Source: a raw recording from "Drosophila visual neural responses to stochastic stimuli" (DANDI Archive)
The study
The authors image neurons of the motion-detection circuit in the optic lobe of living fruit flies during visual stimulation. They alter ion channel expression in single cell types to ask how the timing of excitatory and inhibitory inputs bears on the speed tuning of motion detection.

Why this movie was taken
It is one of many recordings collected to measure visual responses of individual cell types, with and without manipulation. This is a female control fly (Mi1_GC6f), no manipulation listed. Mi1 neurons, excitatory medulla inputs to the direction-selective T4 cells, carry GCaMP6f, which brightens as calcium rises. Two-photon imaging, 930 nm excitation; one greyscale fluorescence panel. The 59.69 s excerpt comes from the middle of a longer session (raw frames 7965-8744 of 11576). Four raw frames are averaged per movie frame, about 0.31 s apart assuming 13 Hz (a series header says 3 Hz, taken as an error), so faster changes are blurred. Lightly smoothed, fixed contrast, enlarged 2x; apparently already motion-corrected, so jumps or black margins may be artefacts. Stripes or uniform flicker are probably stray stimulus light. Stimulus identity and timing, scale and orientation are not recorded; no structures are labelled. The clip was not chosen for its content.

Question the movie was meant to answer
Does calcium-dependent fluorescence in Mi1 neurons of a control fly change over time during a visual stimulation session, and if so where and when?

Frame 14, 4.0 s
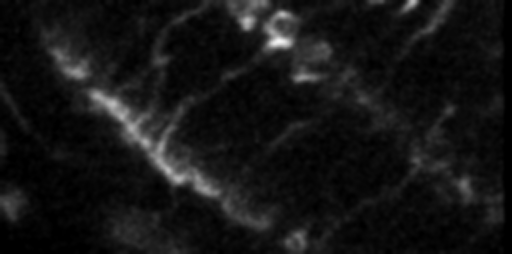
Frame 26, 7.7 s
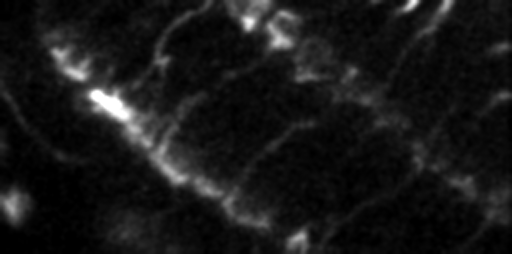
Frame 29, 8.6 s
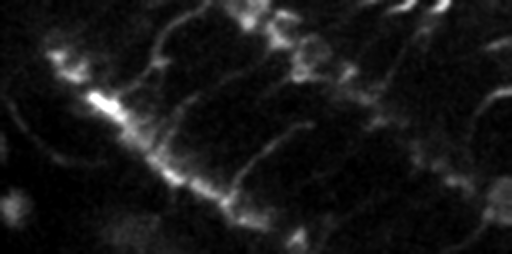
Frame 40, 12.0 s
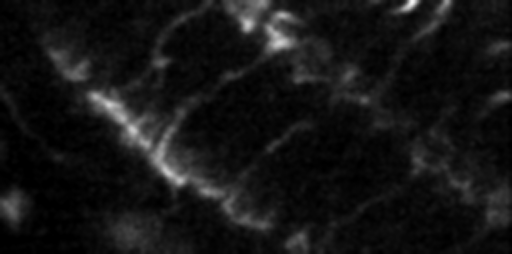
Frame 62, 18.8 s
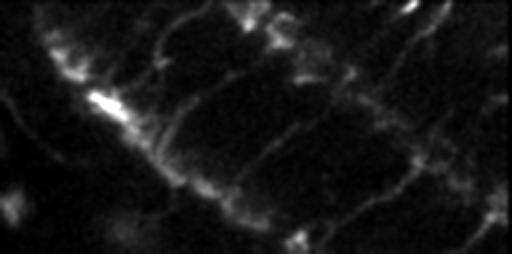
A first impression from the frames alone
Joint Mi1 calcium rises recur about every 10 s, which may reveal the missing stimulus clock. The notes record multi-column upward steps, each after a quieter spell, at about 14.5, 24.6, 34.8, 44.9 and 55.1 s (frames 48, 81, 114, 147, 180). These are about 33 movie frames apart, or roughly 10.15 s if 13 Hz is right. The rise from 4.0 to 5.2 s falls about one interval earlier. The contact sheets fit this: 23.7 s is dim and 24.6 s bright, 33.8 s dim and 35.7 s brighter, 44.0 s dim and 44.9 s bright, 52.6 s dim and 54.5-55.1 s bright. No note pointed out this regularity. Mi1 depolarises to light increments, so one inference is a trial or stimulus epoch that repeats about every 10 s and shares an onset across columns. Alternatives are periodic brain movement (sharper outlines were noted at 24.6, 44.9 and 55.1 s), a periodic instrument effect, or a slow internal rhythm. I picked the events afterwards from notes and stills, and other rises in the stretch lie between them.

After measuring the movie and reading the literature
A 10-second stimulus clock shows in Mi1 calcium
In one part of this fly's visual map, Mi1 calcium is high for about 5 s and low for about 5 s, and a second recording of the same fly keeps the same clock and much of the same finer detail, so an unrecorded visual stimulus very probably drives it.

The stimulus was never seen. No stimulus table was available, so its cause is inferred, chiefly from one pair of recordings of one fly.

The rhythm itself is real, but only in part of the field. Mi1 cells are columnar, so position along M1 is position in visual space. At the upper-left end of M1, and in one arbor group of the other layer, calcium is high for about 5 s and low for about 5 s. Of 36 regions, 14 hold over a fifth of their variance at 32.5 movie frames, or 130 raw frames, and none does at five nearby periods; seven do at 52 frames, so other slow activity is present. In the bright-pixel trace the 10 s cycle holds half the variance (p 0.0005). Many other rises fall off this clock, and several arbors ignore it.

Movement, focus and background explain little here: 12 or 13 of the 14 regions survive their removal. Four-frame averaging and smoothing cannot produce a 10 s cycle, although one minute holds only six cycles and the period is known to about 2%.

The test that matters uses a second recording that starts 362 raw frames later in its own session. A programme started with each session predicts a match at lag 90.5. The slow phases agree to about 2 of 130 raw frames, and a template from the second fits the first without adjustment, r 0.77. Finer detail matches best at lag 91 (r 0.74), against 0.57 at the best other whole-cycle lag. Region by region this holds in 11 of 14 and 8 of 10 entrained regions. Averaged over all regions it disappears, and the second recording has some movement at the same period, with 7 of 10 regions surviving correction. The two are different acquisitions.

Across movies, the period appears in 2 of 5 others: this second recording and another control fly (22 of 39 regions, two phase groups). It is absent in one control (0 of 33), and not seen in two short post-probe stretches.

What alternates is untested. Variability rises in up-phases beyond shot-noise scaling in 14 of 14 and 10 of 10 entrained regions, leaning towards contrast or flicker blocks; light steps or a moving pattern remain possible.

The source paper could not be opened. In the nearest paper opened, Mi1 cells saw 5 s ON and 5 s OFF flashes and responded with a transient and plateau. What remains new is only timing recovered for files that lack it.

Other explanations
1) Light/dark alternation of 5 s each, about 0.2. For: exactly such a protocol has been shown to Mi1 by another laboratory. Against: 22 of 36 ROIs are under the 20% threshold, and up-phases hold session-locked detail. The lack of clear stray light is weak evidence, because this movie's display range is about 5-8 times larger than in the probe movies 2802 and 2502. 2) Slow movement of a pattern across the screen, about 0.2. For: two phase groups in 2212. Against: near-uniform phase in 2734 and 2735 (R 0.89, 0.97), and detail that does not repeat each cycle (mean residual correlation -0.10; a check, though this value is biased negative by the fit). 3) Brain movement or focus, about 0.04: explains 6% of the tip trace and a median 8% per ROI, but 2735 has some dy/dx power at the period; stimulus-locked movement is not excluded there. 4) Instrument gain, about 0.01: neighbours do not follow. 5) Internal rhythm, about 0.03: should not reproduce session-clock phase and finer sequence. 6) Post-hoc choice of steps: true for the list, not for the period. Alternatives 1 and 2 are kinds of stimulus, so they share the 0.92 with contrast blocks.

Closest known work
Nearest opened: PMC13211874 (passages; C2/C3 feedback, eLife 2026). Same: Mi1, GCaMP6f, two-photon; full-field ON and OFF flashes of 5 s each, 10 s per epoch; Mi1 answers light onset with a transient then a plateau. Differs: known full-field light steps; here a subset of columns, unknown stimulus, with extra variability in the up-phase. Left as new: only the recovered timing of these files. PMC11450186 (passages; luminance gain control): 5 s ON/OFF flashes and 5-degree ternary noise stripes at 20 Hz; no matching Mi1 result seen in those passages. PMC8967382 (abstract opening only) and PMC8371135 (abstract opening only): contrast and luminance processing, not this. PMC9474608 and PMC7003801 (the latter an id tried from memory) could not be opened.

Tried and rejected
Pure AR(1) drift; motion, sharpness or background as main cause; a rhythm in every column; one acquisition stored twice. A 10 s sequence that repeats exactly each cycle is unsupported. My earlier statement that 2212 has only a weak peak was too low: it is weak in the field average but present in 22 of 39 ROIs. One script failed on syntax, rerun as a check.

